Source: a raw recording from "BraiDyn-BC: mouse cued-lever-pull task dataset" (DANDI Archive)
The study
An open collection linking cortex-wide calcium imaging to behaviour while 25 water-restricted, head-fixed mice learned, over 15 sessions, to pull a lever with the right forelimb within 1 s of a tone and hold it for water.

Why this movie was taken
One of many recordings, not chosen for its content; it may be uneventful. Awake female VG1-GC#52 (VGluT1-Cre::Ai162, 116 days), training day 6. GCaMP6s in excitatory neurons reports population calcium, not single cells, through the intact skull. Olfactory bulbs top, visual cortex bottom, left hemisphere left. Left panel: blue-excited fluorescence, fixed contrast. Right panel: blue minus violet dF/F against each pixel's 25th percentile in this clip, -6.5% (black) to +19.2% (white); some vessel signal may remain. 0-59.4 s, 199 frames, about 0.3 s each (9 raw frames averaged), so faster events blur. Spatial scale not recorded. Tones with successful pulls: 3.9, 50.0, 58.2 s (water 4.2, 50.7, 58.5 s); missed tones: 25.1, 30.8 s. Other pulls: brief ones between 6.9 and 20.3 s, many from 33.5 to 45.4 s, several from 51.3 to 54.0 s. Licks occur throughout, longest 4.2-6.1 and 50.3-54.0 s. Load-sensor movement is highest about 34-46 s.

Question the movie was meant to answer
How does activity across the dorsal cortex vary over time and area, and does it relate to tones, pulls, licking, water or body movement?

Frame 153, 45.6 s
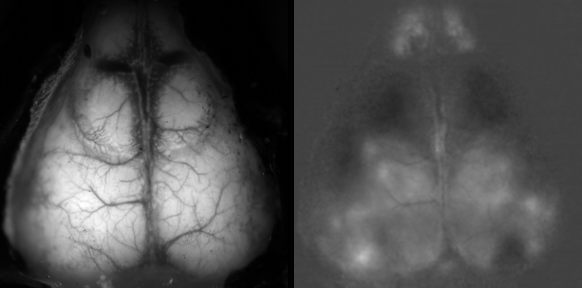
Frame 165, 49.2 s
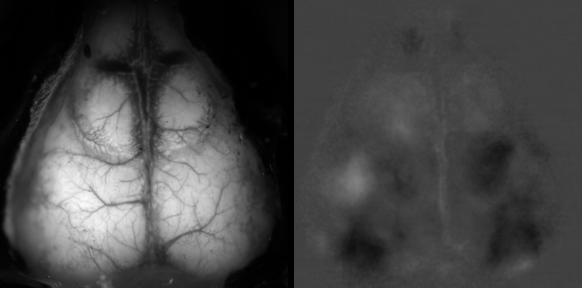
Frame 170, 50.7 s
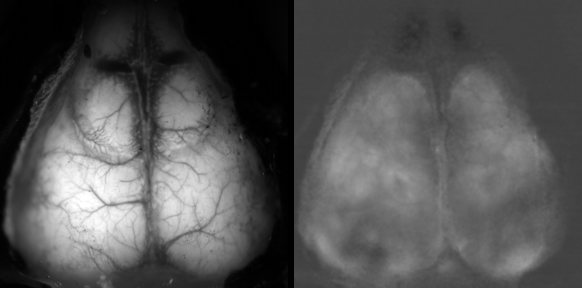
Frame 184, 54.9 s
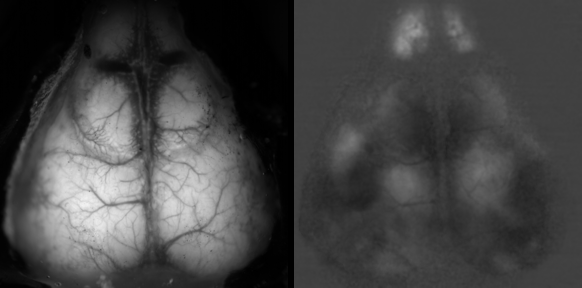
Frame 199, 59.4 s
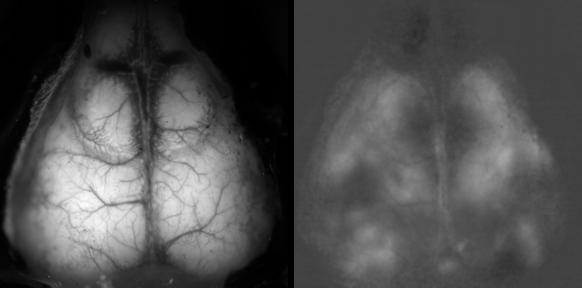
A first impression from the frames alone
A fixed subfield of limb cortex changes sign: a dim hole inside an active ring while drinking, then the most active spot when licks and pulls stop. The notes treat limb cortex as one field, but the close-ups show internal structure. At 50.7 and 52.5 s the left limb field forms a ring or horseshoe around a dim centre; at 54.3 s, just after the last lick and pull, a compact focus fills about that same place, and it persists more weakly at 54.9 s. The same place appears as a dim centre at 41.4, 42.3, 49.2 and 59.4 s, as an isolated trough at 2.4 and 23.7 s, and as an isolated focus at 8.4 s, after the first drink. A static skull or vessel shadow should not reverse sign. Inference: one limb's representation is suppressed or unloaded while its surround is active, and is then re-engaged when the mouse releases the lever or shifts posture. Surround inhibition between limb maps is an alternative.

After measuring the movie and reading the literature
One small limb patch briefly differs from surroundings
In one mouse, a small patch of left body-sensing cortex rose slightly less than its surroundings during one drinking bout and then slightly more before the bout ended, and because the same patch also differed from its surroundings once under anaesthesia, it is probably an ordinary part of the body map, although its link to drinking could not be settled.

Two tests could not be run: no limb touch map names the body part, and no posture video shows whether the hindlimb moved. One needed test came out against the behavioural claim: 0 of 3 other task mice show it.

The limb region of dorsal cortex holds neighbouring maps of forelimb, hindlimb and trunk (established knowledge). The first reader saw a hole inside an active ring during drinking become the brightest spot when the bout ended.

The pattern is there, as one strong event in one mouse. At a stable place in the left limb field, centre minus ring moves from -1.9 % at 51.9 s to +3.0 % at 54.3 s, against frame noise near 0.3 %, with motion at most 0.1 pixel. It survives in blue light alone and after regression, though the violet subtraction supplies nearly half of the hole and all of the hole in the first drink. The swing is large, but having both signs is common: 28 % of cortical sites do in this clip. Its zero line depends on the per-pixel baseline of the excerpt.

Three details change. Nothing drops below baseline: the hole stands 6-9 % above it and tracks its ring. The contrast starts rising at 52.2 s and is positive by 53.1 s, while licks continue to 54.0 s. The focus is about twice as wide as the hole, and the right counterpart is weak.

Behaviour is unsettled. The contrast rises over 12 bout ends (p<0.001), more than at 99.3 % of cortical sites, but without the bout that prompted the idea p is 0.056.

In the same mouse under anaesthesia, without lever or water, the spot is a hole for 2 frames and a focus for 19; only 1 % of sites there do both, and the local focus map matches (r 0.79). In the rest movie the spot is unremarkable. So 1 of 2 same-mouse movies supports a fixed subfield.

I read it as probably an ordinary map subdivision with a small signal of its own (about 65%). The cause of the contrast is untested. Behavioural re-engagement stays possible (about 17%).

I found nothing about this sequence in the source paper, which averages over atlas regions. The nearest paper I opened, PMC7026117, reports separately activating limb maps in waking and anaesthetised mice. What remains new is one sequence in one mouse.

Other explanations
1) Limb field relatively disengaged in drinking, re-engaged at release or posture shift: about 17%. For: contrast rises +0.60 % over 12 bout ends (circular-shift p<0.001; right +0.44, p=0.03); 99.3rd percentile of cortex, 99.6th of limb sites. Against: without the 54 s bout that suggested it, +0.48 %, p=0.056; the rise starts before release; no focus after 42.2 s (-1.0 %); 0 of 3 other mice (p 0.27-1.0).
2) Surround inhibition between limb maps: about 5%. Centre and ring rise together (r 0.99) and contrast is unrelated to ring level (-0.08). Weak evidence; inhibition was not measured.
3) Haemodynamic subtraction: about 8% as sole cause. It supplies nearly half of the hole and all of the 5 s hole, not the focus. Violet here is implied from an 8-bit display, not raw.
4) Fixed gain, expression or vessel shadow: about 3%. It cannot give both signs on a raised ring here, though in mice 3 and 5 contrast largely follows ring level (r up to 0.86).
5) Motion: excluded at this size.
Remainder: none of these.

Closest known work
Nearest: PMC7026117 (opened in passages): spontaneous forelimb, hindlimb and whisker motifs in mouse S1 match sensory maps, and their frequency under anaesthesia tracks that in quiet wakefulness. Same: limb fields activate separately in both states. Differs: voltage dye, no lever or lick task, no centre-ring contrast. Left as new: one hole-to-focus sequence late in a drinking bout, in one mouse.
PMC7332290 (opened in passages): hindlimb cortex GCaMP in a lick task covaries with body/hindlimb movement. Differs: no subfield contrast at lick offset.
PMC7179949 (opened in passages): LocaNMF separates limb subregions in lever-grab widefield data; bilateral upper-limb modulation at grab. Differs: no ring-to-focus sequence.
PMC10986998 (opened in passages): forelimb and hindlimb S1 carry most information on rest versus locomotion. Differs: ROI decoding.
PMC10097678 (opened in passages): forelimb S1 mapped during paw displacement; hindlimb S1 a separate control site.
PMC8285666 (NOT opened, abstract only): orofacial activity transiently reduced before delayed licking; different area.

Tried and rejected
Motion (at most 0.1 px). Violet gain 0-1.5 and regression: hole and focus survive, hole depth changes twofold, 5 s hole does not survive. Whole-clip contrast against licking (-0.23, p=0.06), pulls (-0.16, p=0.32), body movement (-0.23, p=0.22): none significant. Bout ends: positive in the main clip, absent in 3 other mice; homologous sites there were picked by eye, a weakness that could hide an effect. Water-aligned contrast in mice 2 and 3: no consistent sign. Hole and focus maps only moderately anticorrelated (-0.38). Anaesthetised right-side stimulus as a body map: cortex-wide, unusable. Site null: sign change common in main (28 %) and rest (48 %), rare under anaesthesia (1 %).
PROCESSING: averaging 9 raw frames (0.3 s) hides fast order but cannot create the 2-3 s swing. The per-pixel 25th-percentile baseline can shift a fixed offset between centre and ring, so the sign (zero line) depends on the excerpt; the 4.9 % swing does not. Frames 1-8 touch the black display limit and were excluded from the whole-clip statistics in checks, but not in all of checks. One minute was sampled from a longer session.

